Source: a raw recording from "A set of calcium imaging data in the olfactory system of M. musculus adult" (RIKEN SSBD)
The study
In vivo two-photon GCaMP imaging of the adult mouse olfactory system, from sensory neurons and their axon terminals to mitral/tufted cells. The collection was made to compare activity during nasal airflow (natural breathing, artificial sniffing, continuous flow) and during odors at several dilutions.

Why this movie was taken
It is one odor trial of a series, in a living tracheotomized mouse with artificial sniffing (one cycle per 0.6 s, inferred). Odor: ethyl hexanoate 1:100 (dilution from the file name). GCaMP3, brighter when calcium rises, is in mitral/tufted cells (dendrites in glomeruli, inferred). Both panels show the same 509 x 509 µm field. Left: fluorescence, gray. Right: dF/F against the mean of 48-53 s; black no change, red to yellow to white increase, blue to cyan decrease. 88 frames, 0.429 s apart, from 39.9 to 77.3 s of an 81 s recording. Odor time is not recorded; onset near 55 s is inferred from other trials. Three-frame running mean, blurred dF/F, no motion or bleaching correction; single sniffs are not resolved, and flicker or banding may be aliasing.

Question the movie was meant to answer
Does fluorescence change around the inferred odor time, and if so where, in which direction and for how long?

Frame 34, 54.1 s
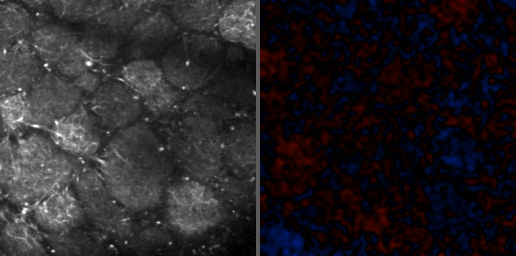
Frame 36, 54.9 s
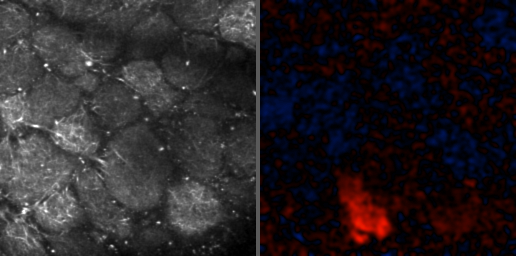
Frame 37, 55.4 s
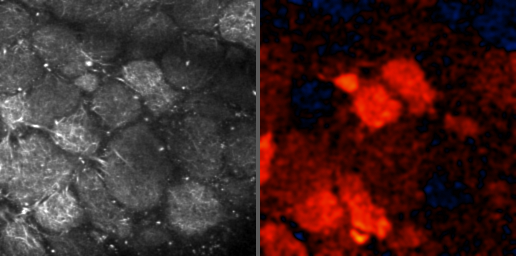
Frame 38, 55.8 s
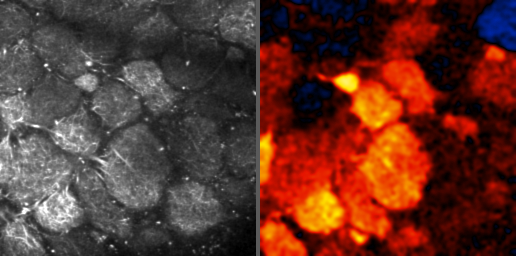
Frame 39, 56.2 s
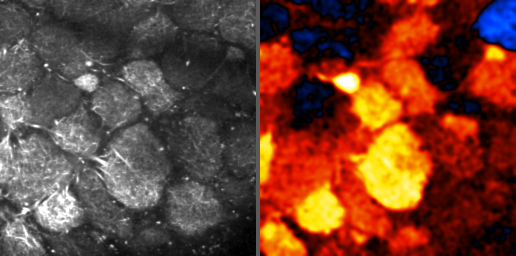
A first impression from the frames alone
The big oval is late at both odor onset and odor offset, which fits a delay better than a high threshold. Seen: the first responders rise from about 54.1-54.5 s. The big oval is nearly flat at 55.4 s and fills abruptly at 55.8 s. At the end, the first responders, small bright glomerulus and round neighbour lose about half their rise at 67.4 s, while the big oval barely dims until 67.8 s. Reasoning: if odor concentration ramps up and down in the nose, a high-threshold glomerulus should switch on late and off early, and a sensitive one on early and off late. Late at both ends fits neither. Inference: odor may reach this receptor's epithelial zone later (sorption along the mucosa, a known idea), or its sensory neurons or local circuit may be slow both to activate and to release. The earlier notes treated the two lags separately.

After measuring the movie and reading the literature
One glomerulus starts late and stops late
In three trials of a fruity odor in one mouse, one large glomerulus (the relay station for one odor receptor) brightened and dimmed roughly 0.2 to 0.6 s after all seven neighbors that could be timed well, but those seven also sank below their resting level when the odor ended, so the late dimming may be partly or largely their effect rather than a true delay.

Each glomerulus gathers the axons of one receptor type, and its mitral/tufted dendrites respond with their own timing. The first reader saw one big oval glomerulus brighten after its neighbors at odor onset and dim after them at offset, and argued for a delay over low sensitivity.

First, what is missing. The deciding tests, other dilutions, other airflow rates, recorded odor times and imaging of sensory terminals, could not be run. A fit of when each fall begins, meant to avoid a confound described below, had the oval later in all three trials for only 5 of 7 comparators, and it recovered a known shift poorly.

The observation itself holds. Against 7 of 7 glomeruli that rise and fall strongly enough to time, the oval is later at half-rise and at half-fall in 3 of 3 trials. With weak regions included it is 12 of 14 at onset, 10 of 14 at offset and 9 of 14 at both. Mean lags in the seven are 0.24-0.59 s and 0.19-0.41 s. Scanning order, tested inside the movie, and motion do not explain this. The movie is a three-frame running mean sampled every 0.43 s, which adds 0.03-0.18 s of error per trial and makes sizes uncertain, but the sniff clock fell differently in each trial and the sign stayed.

The interpretation is partly supported. With symmetric odor ramps, a high threshold gives a late rise and an early fall; a delay or slow kinetics gives late at both ends. Sniff ripple in the oval is not flattened relative to two comparators, which speaks against slow kinetics, though the fall fit chose slower decay in two trials.

The main confound is biological. All seven usable comparators sink below baseline after the odor; the oval does not. Such undershoot alone makes 0.10-0.26 s of apparent offset lag, and of five regions without undershoot, all weak, only one shows the offset lag in all trials. A late start plus neighbor undershoot therefore remains a close rival (38% against 45%). Lags are also not clearly equal: after undoing the running mean, onset exceeds offset for 3 of 4 comparators.

Aliased sniffing gave one more clue. The oval's sniff-locked phase differs from the lower-left round's by -0.18 s, or equally +0.42 s. The second fits a delay; the data cannot choose.

Seen: late rise and late half-fall of one glomerulus in one mouse. Untested: any cause, including mucosal sorption.

Glomerulus-specific latencies and diverse offsets are published; PMC6397951 is nearest, with PMC8059884. What is left is the pairing of the two lags. The source paper was not found.

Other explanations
1. Late or high-threshold recruitment at onset, and an offset lag made mainly by the neighbors' undershoot. About 38%. For: points 1 and 2 above; 1 of 5 undershoot-free regions shows the offset lag. Against: with symmetric ramps a threshold pulls the fall early by more than undershoot delays it. I did not simulate slow arrival with fast clearance, which would weaken this objection.
2. Slower release or kinetics in the oval. About 12%. For: doubling the decay constant gives +0.24/+0.30 s; the fall fit chose slower decay for the oval in two of three trials (0.35 and 0.5 s against 0.2 s in the usable comparators). Against: it would halve relative sniff ripple (0.55 to 0.28), yet the oval has 0.38-0.40 against 0.32-0.37 (lower-left round) and 0.24-0.28 (small bright), though less than mid round (0.48-0.55).
3. Pure high threshold, symmetric ramps, no undershoot effect. About 2%.
4. Supralinear or saturating indicator. About 2%: opposite signs at the two ends; small bright has a similar plateau and falls 0.15-0.25 s earlier.
5. Raster, running mean, sniff aliasing, motion. About 1%: the sniff clock differs between trials (0.203/0.145/0.077 s) and the lag keeps its sign. Averaging and sampling do add 0.03-0.18 s of error per trial, so sizes are uncertain.

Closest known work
Nearest: PMC6397951 (opened, passages): juxtaglomerular onset latencies are set by the glomerulus, spread over about 150 ms; some glomeruli outlast the odor and others fall quickly. Same: timing belongs to the glomerulus. Differs: interneurons; onset and offset lags not paired in the passages read.
PMC8059884 (opened, passages): glutamate onto mitral/tufted tufts differs by glomerulus in onset latency (10th-90th percentile about 195-450 ms) and duration; some responses outlast the odor. Differs: no onset-offset lag pairing in the passages read.
PMC6597857 (opened, passages): artificial inhalation, diverse mitral/tufted onset latency and duration at 0.25 Hz.
PMC3027679 (opened, passages): nasal flow reshapes bulbar responses; cites sorption.
PMC6826284 (opened, keyword search for latency, delay, transit time gave no match; abstract): questions the chromatographic theory.
PMC6768483 (opened, passages): glomerular dynamics over about 200 ms.
PMC6674558 (Spors 2006): could not be opened.
Left as new: only the pairing of onset and offset lags, with an ambiguous sniff phase, in one glomerulus of one mouse.

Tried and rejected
Raster as the cause: rejected, lower-lying wedge and lower-left round lead the oval. Drift: up to 0.35 px. Indicator nonlinearity: opposite signs. Fall-start fit: too noisy to decide, 5 of 7. Equal lags as proof of delay: not kept; they hold for 1 of 4 comparators deconvolved, though running-mean traces differ by at most about 0.22 s in the 7. Late rise goes with late fall across non-oval tiles (rho 0.52, 0.68, 0.61), but tiles are not independent and fall time also tracks undershoot (0.35, 0.49, 0.42) and, in two trials, plateau size (0.51, 0.53). A check's undershoot was oversized; replaced in a check. Upper-left and left-big disagree: oval not later at half-fall in every trial. Baseline sniff drive: negligible in the oval (0.01) and 0.11-0.20 in six regions, but also small in small bright and wedge (0.04-0.07), so it does not explain the order.

